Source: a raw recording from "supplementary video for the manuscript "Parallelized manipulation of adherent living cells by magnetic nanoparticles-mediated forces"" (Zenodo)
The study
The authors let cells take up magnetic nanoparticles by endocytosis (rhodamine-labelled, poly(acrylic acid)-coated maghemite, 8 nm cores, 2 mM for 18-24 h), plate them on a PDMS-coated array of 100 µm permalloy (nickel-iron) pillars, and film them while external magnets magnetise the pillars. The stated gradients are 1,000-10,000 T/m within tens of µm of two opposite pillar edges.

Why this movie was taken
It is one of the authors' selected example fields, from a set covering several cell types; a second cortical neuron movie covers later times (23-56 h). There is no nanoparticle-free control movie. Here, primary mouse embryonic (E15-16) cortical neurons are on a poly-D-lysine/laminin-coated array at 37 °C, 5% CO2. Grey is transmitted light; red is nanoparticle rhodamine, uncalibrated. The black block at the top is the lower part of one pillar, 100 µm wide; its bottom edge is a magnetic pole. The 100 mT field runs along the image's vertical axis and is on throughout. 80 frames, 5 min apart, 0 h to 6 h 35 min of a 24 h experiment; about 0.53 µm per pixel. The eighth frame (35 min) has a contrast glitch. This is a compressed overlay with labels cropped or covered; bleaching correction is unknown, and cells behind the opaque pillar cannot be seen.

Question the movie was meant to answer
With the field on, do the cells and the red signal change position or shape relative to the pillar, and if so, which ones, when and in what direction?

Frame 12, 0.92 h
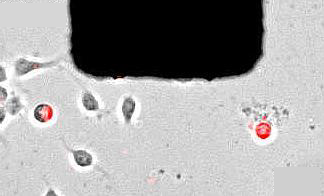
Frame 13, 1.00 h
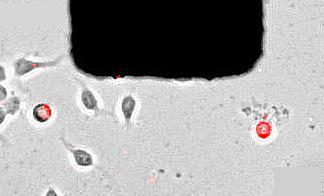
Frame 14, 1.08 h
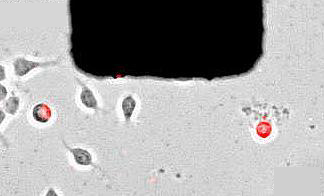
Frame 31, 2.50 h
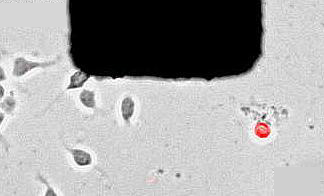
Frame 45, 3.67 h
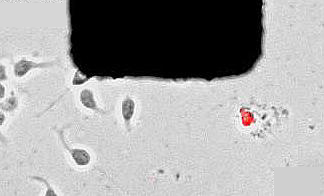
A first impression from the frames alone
A long-static loaded cell vanishes as a spindle cell appears at the corner within one frame interval, trailing a thread. Seen: the round cell stays near its site for over 2 h, is gone by 2.42 h, and a spindle-shaped cell about 19 µm away touches the pole corner with a thread pointing back along the path. The cell then shortens against the pillar. Inference: a hold that fails suddenly, with stored or rising magnetic pull released at once, fits better than crawling, because the step exceeds ordinary neuronal migration. The arriving cell shows no rhodamine, so its identity is inferred from timing and the thread. Rapid recoil of a cell process anchored on the pillar is an alternative.

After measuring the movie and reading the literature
Particle-loaded neuron leaps to magnet, leaving a thread
One round nerve cell filled with magnetic particles stayed near one spot for over two hours while its particles gathered on one side, then crossed about 19 µm to a magnet's corner within five minutes and left a thin thread behind; the authors already describe this event as fast directed migration.

The limits come first. This is one leap by one cell, filmed every 5 min, with no field-off or particle-free movie, so its cause and mechanism are untested.

A rounded, heavily loaded cortical cell sat to the lower left of a magnetised pillar for 2 h 20 min, moving about 1 µm per frame. Its red signal, which at first covered 88% of it, collapsed into a cap over about a quarter, on the right-hand side, and small dark knobs stood there in the last three frames. Between frames 29 and 30 the cell disappeared, and a spindle of similar area appeared about 19 µm away, touching the pole corner. A thin line ran back to the rear of the vacated footprint. Its rear part was still visible at the end, over 4 h later.

The observation is real. Compression and red thresholding could hide faint red or a thin tube, and coarse sampling makes any quick move look like a jump, but neither could move a cell or draw a lasting thread. The spindle is very likely the same cell. 'Long-static' needs qualifying: the cell changed inside before it moved. Its slow creep, however, is not clearly above that of unloaded neighbours, and part of the later 'shortening' is occlusion.

A magnetic cause is the best reading. Two of three trackable red-bearing cells reached the pole, against none of three red-free neighbours, two of which were closer. Against it, the third, faintly red cell drifted slightly away, and the cap did not point along the final path.

How the force acted is open. Sudden loss of grip is one route, and no tube towards the corner was found in frame 29. The other route is a fast protrusion that reached the pole first and towed the body: the second cell took its largest step, 6.6 µm, as its process met the pillar, and a particle-tipped tube reached the pole within one interval in S9, though there the soma stayed. Stored or rising pull is not measured. Speed does not settle it, since published fast-quartile steps average 2.4 µm/min and 12.9 µm, and this step is only about 1.6 times faster.

The authors report the event: a protrusion at the particle-rich region at 2 h 10 min, then polarisation and migration to the pillar at 2 h 25 min, about 190 µm/h. What is left is the lasting thread and the untested release idea; standstill followed by a jump on adhesion failure is known from slingshot migration. This sharpens a published event and is not a new finding.

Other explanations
1. Whole-cell hold that fails suddenly (the reader's reading), about 0.4; a route within the best reading. For: 27 measured steps with a median near 1 µm, then 19 µm; thread from the rear; no tube detected in frame 29. Against: capping and knobs come first; stored or rising pull is not measured; a steady force would suffice once grip is lost; 5 min sampling cannot separate one release from several quick steps; the other attracted cell moved gradually.
2. Tube-first contact, then towing or recoil, about 0.35; the other route. For: the second cell's largest step is the interval in which its process meets the pillar (n = 1), and one S9 tube reached the pole within one interval. Against: the line search finds no tube at frame 29, so it would have to form and tow within 5 min; in S9 the soma stayed.
3. Ordinary saltatory neuronal migration, about 0.15. Published fastest-quartile cortical means are 2.4 µm/min and 12.9 µm per step, against about 3.9 µm/min and 19 µm: only 1.5-1.6 times more, and means are not maxima, so the reader's speed argument is weak. Against: no leading process before the step, landing on the pole corner.
4. Cell floated off and another came from behind the pillar, about 0.04. Against: simultaneity, similar area, thread tracing to the vacated footprint.
5. Splice or missing frames, about 0.03.

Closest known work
NEAREST: PMC7555211 (opened): the same movie and event, read as polarisation, protrusion and directed migration. Left as new: the thread still at the old site over 4 h later, and the abrupt-release reading, which is untested.
PMC5962660 (opened): review; cortical neurons loaded with magnetic particles start migrating to magnetic poles above about 250 pN; same kind of response, no abrupt release in the passages read.
PMC6414652 (opened): slingshot migration, trailing-adhesion failure triggers sudden recoil and fast translocation; same standstill-then-jump pattern, but powered by cell contraction and matrix recoil in fibres, not a magnet.
PMC2440755 (opened): saltatory steps of cortical neurons, 1.8-2.4 µm/min and 4.4-12.9 µm per step; slower and shorter, no magnets.
PMC7490296 (opened): review; reduced soma adhesion helps propel somal translocation.
PMC11473597 (title and abstract only): retraction fibres left behind migrating cells; fits the thread.
PMC8946034 was queried but returned no passages, so not used.

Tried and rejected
Drift and splice: rejected after registration and a change-elsewhere test, though two of three regions were high-normal. A pre-existing fibre: none in medians before frame 30; per-frame contrast at x 54-61 is a median of about 4 levels in frames 1-28 but 14 in frame 29, where the cell and knob border that stretch, so frame 29 alone is not clean. A tube in frame 29: none above the level of earlier frames. Red at the corner after the leap: none. Creep as a precursor: not clearly above neighbour noise. A whole-cell leap in S9: none above noise, with limited sensitivity for pale somas; large 'right cell' red-centroid steps at frames 79-94 are low-signal red and the tube event. General bleaching as cause of the cap: unlikely, as the second cell kept 200 of 271 red px at frame 40, but red in the overlay is saturated and uncalibrated. Could processing have made it? This is a compressed overlay; compression and the red threshold could sharpen the cap edge, hide faint red and blur a thin tube, and 5 min excerpting makes any fast movement look like a jump. They could not move a cell-sized body or draw a thread lasting 51 frames. Medians were used for display only; the leap is in single frames. S7 could not be opened.

